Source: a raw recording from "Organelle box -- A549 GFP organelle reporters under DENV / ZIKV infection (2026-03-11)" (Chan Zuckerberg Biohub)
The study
Live A549 human lung adenocarcinoma cells, each well carrying one GFP-tagged organelle marker, were imaged every 6 hours on a spinning-disk confocal in two uninfected wells, a Dengue-virus well and a Zika-virus well.

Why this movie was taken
It is one field of the Zika well (D2) for the LAMP1 marker, one of 9 Zika fields; Dengue and uninfected fields share its layout and fixed contrast. Left: GFP-tagged LAMP1, a marker for lysosomes, as the archive's maximum projection, which may not span the full cell depth; gamma 0.7, and the brightest parts can saturate. Right: label-free phase, one plane, reconstructed from brightfield. No channel reports which cells are infected. Four frames, at 0, 6, 12 and 18 h after the first frame; filming began a few hours after virus was added, exact delay and dose not given. 0.353 µm per pixel. Cells can move, divide or detach unseen between frames. Bleaching, drift and focus are uncorrected. Fields of one well may overlap and are not independent replicates.

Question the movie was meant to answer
Do the amount and arrangement of LAMP1 signal, and the cells' shape and number, change over 18 h in a Zika-exposed well, and does any change differ from uninfected wells?

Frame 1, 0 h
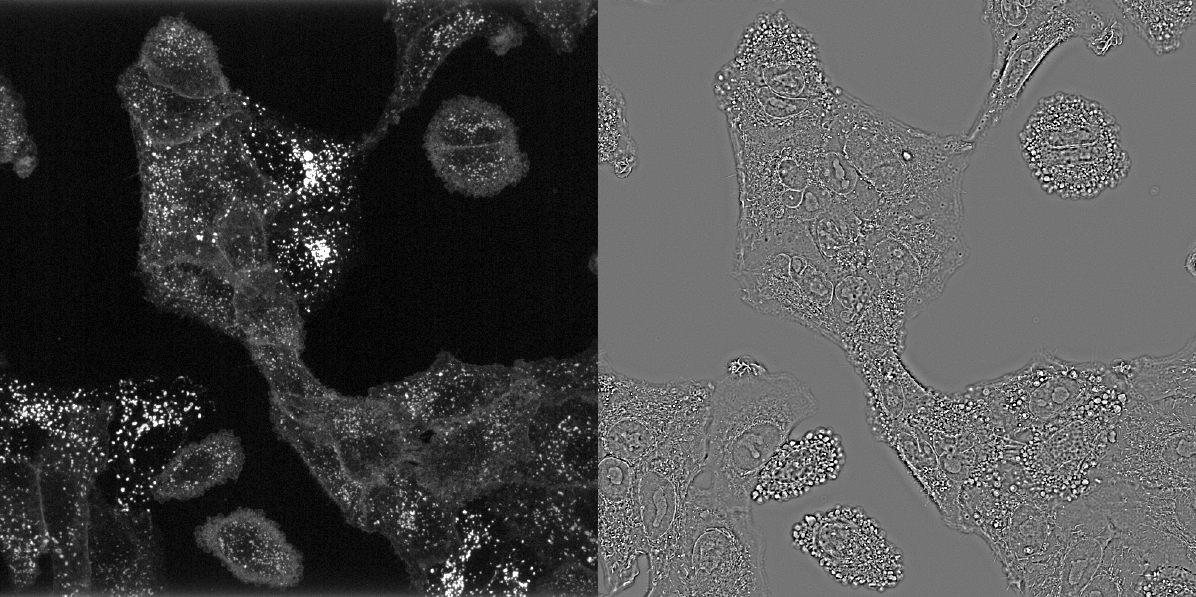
These A549 lung epithelial cells carry GFP-tagged LAMP1, a heavily glycosylated protein of the late endosome and lysosome membrane. New LAMP1 leaves the Golgi and reaches lysosomes directly or, mainly, by way of the plasma membrane (PMC13193097). Motors then carry lysosomes along microtubules between the periphery and the perinuclear region. Zika meets this pathway early: in other work it fuses in acidified late endosomes within about 10 to 15 minutes of infection, without meeting LAMP1-positive lysosomes (PMC6500006), so the first wave of entry was probably over before filming. It then replicates on ER membranes, and A549 cells later round up and die. The series asks whether lysosomes and cell survival change along that course.

A few hours after virus was added, most cells are spread and joined in islands, with intact outlines and clear nuclei in phase. LAMP1 handling already differs between neighbours. Many cells hold small scattered puncta plus a faint haze and lit cell borders, so some LAMP1 sits at the surface, perhaps from overexpression. A few have larger, brighter lysosomes with little surface signal, scattered in the lower-left cells but densest in one cluster in two cells at the large island's edge. Several isolated cells are compact with blebbed margins; one is crossed by a LAMP1-lined boundary with a nucleus pressed against each side, probably two daughters just after division. Uninfected wells hold the same mixture, including bright-LAMP1 and bleb-edged cells, so none of this variation points to Zika.

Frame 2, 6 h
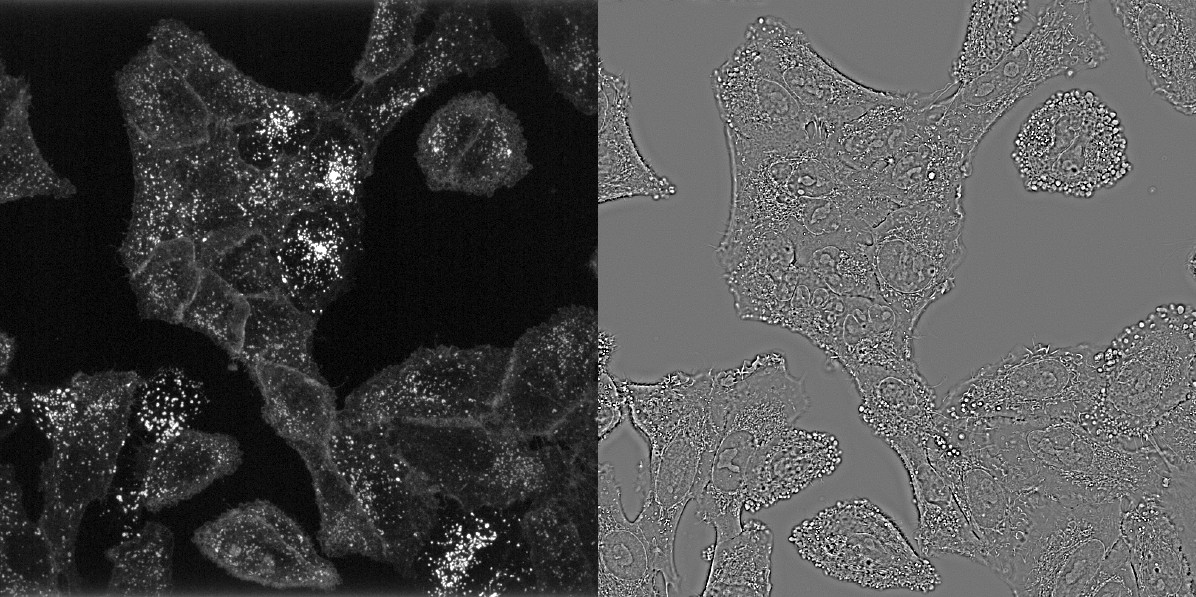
The cells remain alive and motile, with no obvious Zika-type damage: islands reshape, an isolated bleb-edged cell spreads into a tapered form, and phase shows no clear wave of rounding or loss. Cells at the lower left have pulled back, opening gaps between them.

The large island now has three cells with bright lysosomes at its edge instead of two. The upper one, which had a large nucleus at 0 h, probably divided unseen and shared its lysosomes between daughters. The two upper cells together hold about the same bright LAMP1 as that one cell did, split roughly 40:60, as far as saturation allows a reading; a neighbour switching on extra LAMP1 should instead have raised the total, although a cell moving in remains possible. Each keeps a dense cluster with scattered puncta around it, as expected if dynein gathers lysosomes near the microtubule-organizing centre. Their neighbours still show LAMP1 at their borders, so the cell-to-cell difference persists.

The compact pair keeps its LAMP1-lined boundary, now turned, with brighter puncta gathered on both sides; this supports two adjoining cells. An uninfected well shows the same sharing in the same interval, one rounded bright-LAMP1 cell giving way to two spread ones, so infection is not needed to explain the extra bright cell.

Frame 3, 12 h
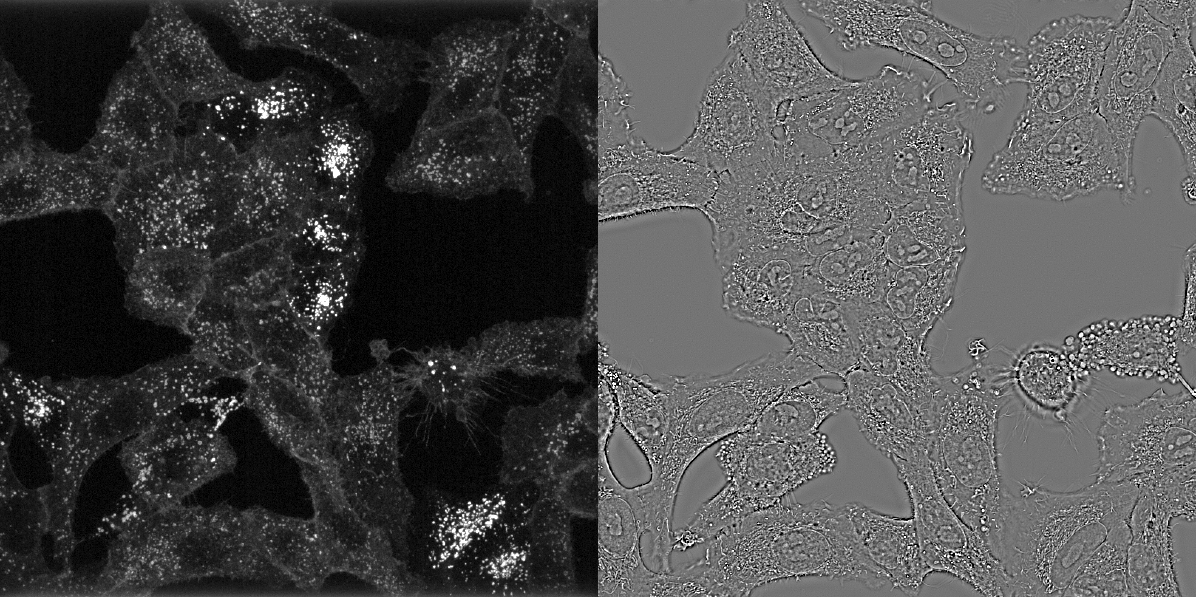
The cells keep migrating, spreading and probably dividing. The large island now has four cells with bright lysosomes at its edge. Where one large cell with a very large nucleus lay lowest, two smaller ones sit together, each with a nucleus in phase and its own cluster. Their combined bright LAMP1 is close to what the single cell held at 6 h, split roughly 40:60. Unseen division, with lysosomes partitioned between daughters, is the likeliest reading, and it would let the bright-LAMP1 state pass through a lineage without infection.

The compact pair has probably spread into two flat, adjoining cells, with lysosomes scattered through both, supporting the post-division reading. Left-hand and lower-left cells now contact the large island, so gaps there are being bridged.

One cell to the right has rounded up, with thin LAMP1-lit fibres radiating from it and bright internal spots. Such retraction fibres are typical of mitotic rounding, and an uninfected well holds a rounded cell with the same radiating fibres, followed by two spread cells. Early death or detachment, including from Zika, could look similar, and detaching interphase cells also leave retraction fibres (PMC10165398). The bleb-edged cell beside it resembles those present since 0 h, so it adds little to the case for death. One rounded cell is not a cytopathic wave, and most neighbours remain spread.

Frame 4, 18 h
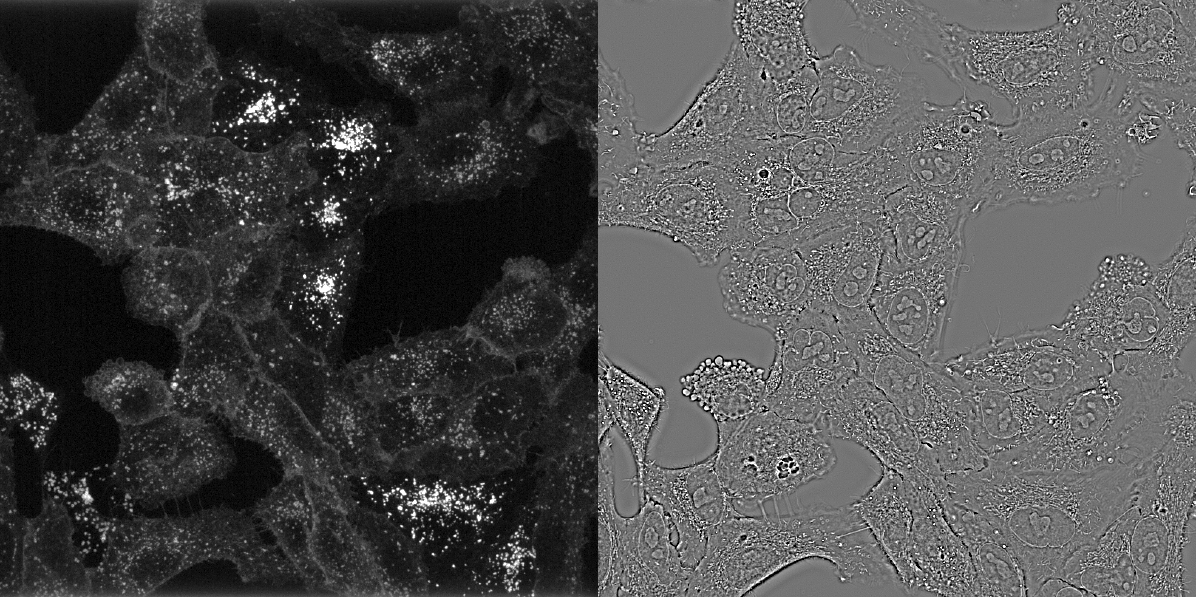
The cells continue to spread and close gaps, with no widespread cytopathic effect by 18 h. In other work Zika-infected A549 cells begin to round about 24 h after infection (PMC9431523), so this interval may end just before damage would show. The rounded cell with retraction fibres is gone; flat, nucleated cells with fine lysosomes now fill its site, including an adjoining pair that could be its daughters. This favours mitotic rounding and respreading over death, though unseen detachment and infilling by neighbours remain possible.

The large island keeps its four bright-LAMP1 edge cells, each still with a clustered lysosome pool, so this state persists. At the lower right, an already flat bright cell has its lysosomes drawn out from a patch about 31 µm long into a band of about 44 µm beside the nucleus. Averaged over cell area, LAMP1 is now about a fifth to a quarter below its 0 h level while the field's total is little changed, so the signal is spread over more cell area rather than lost.

One cell at the lower left is compact and blebbed, like several at 0 h. The cell below it is more unusual: it holds large, dense inclusions or vacuoles in phase, with only hazy LAMP1 around them. Elsewhere, two cells each hold a single dense inclusion ringed by LAMP1, as expected of engulfed material reaching lysosomes. Zika can cause ER-derived vacuoles in other work (PMC6971992), but uninfected cells here also bleb and form vacuoles, so neither sign can be assigned to virus.

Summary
LAMP1 is carried to late endosomes and lysosomes directly from the Golgi or via the plasma membrane, and microtubule motors set where those organelles sit. At 0 h, most of these A549 cells held scattered lysosomes with some LAMP1 at their borders, while a few held larger, brighter lysosomes, often clustered. That difference persisted. The large island's edge had two bright cells at 0 h, three at 6 h and four at 12 and 18 h, probably through unseen divisions: at each step the two new cells together held about the bright LAMP1 of the one they replaced, as far as saturation allows a reading.

Meanwhile the cells migrated, spread and bridged gaps. The compact pair of 0 and 6 h had probably flattened into two adjoining cells by 12 h. A cell rounded at 12 h had gone by 18 h, with flat cells at its site, which favours mitosis but does not exclude detachment. Compact, bleb-edged cells were present from the start, so the one at 18 h is not a new sign. Its neighbour's dense inclusions stood out, yet most cells looked healthy. Zika fuses in late endosomes soon after uptake in other work (PMC6500006), but infection was not visible here.

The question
The movie and its controls answer partly. LAMP1 averaged over cell area fell by about 22% over 18 h, mostly in the first 6 h, while the field's total stayed within about 10%, so the signal was diluted as cells spread and grew, perhaps with some bleaching. Four uninfected fields fell by about 15 to 33% and a second Zika field by about 14%, so the decline is not specific to Zika. Lysosome arrangement changed within individual cells without a shared collapse or clustering. More bright cells at the island edge (0 to 12 h) probably reflect division rather than induction; an uninfected well shows one rounded bright cell followed by two bright cells. Cells covered about 61% of the field at 0 h and 85% at 18 h, against 47 to 58% rising to 54 to 86% in the uninfected fields. Cell number probably rose, although migration contributes. No widespread cytopathic effect appears by 18 h, as expected if A549 rounding starts about 24 h after infection (PMC9431523). Nothing here clearly differs from uninfected wells, but infected cells are unmarked, the fields are few, and saturation, projection depth, focus and bleaching could hide a small effect.

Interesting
1. Bright lysosomes accompany weak border LAMP1, whereas dimmer cells show clearer borders (all frames), and bright cells in an uninfected well share the pattern. Bright cells may deliver or retain LAMP1 in lysosomes more efficiently, or hold more lysosomal mass; their flatness may also weaken the haze. The contrast is fairly certain, its cause is not. Surface LAMP1 antibody without permeabilization, plus LysoTracker and total GFP, would test this; tracking every 10 minutes would test inheritance.

2. The compact pair stayed bleb-edged and unspread at 0 and 6 h, then had probably flattened by 12 h. Respreading after division usually takes an hour or two, so adhesion may have been delayed, perhaps by recent plating or stress. Uninfected wells also hold compact, bleb-edged cells, one group for all 18 h, so Zika need not be involved. Confidence is moderate to low. Frequent imaging with a membrane and chromatin marker would test it.

3. Dense inclusions at 18 h are of two kinds. Single ones in two cells have LAMP1 rings, which suggests engulfed material in lysosomes. The large cluster at the lower left lacks clear rings and could be debris before lysosome fusion, lipid, or ER- or macropinosome-derived vacuoles. Vacuoles also appear in uninfected cells. Confidence in any one is low. Dextran uptake, lipid and ER markers, and Zika envelope staining would separate them.

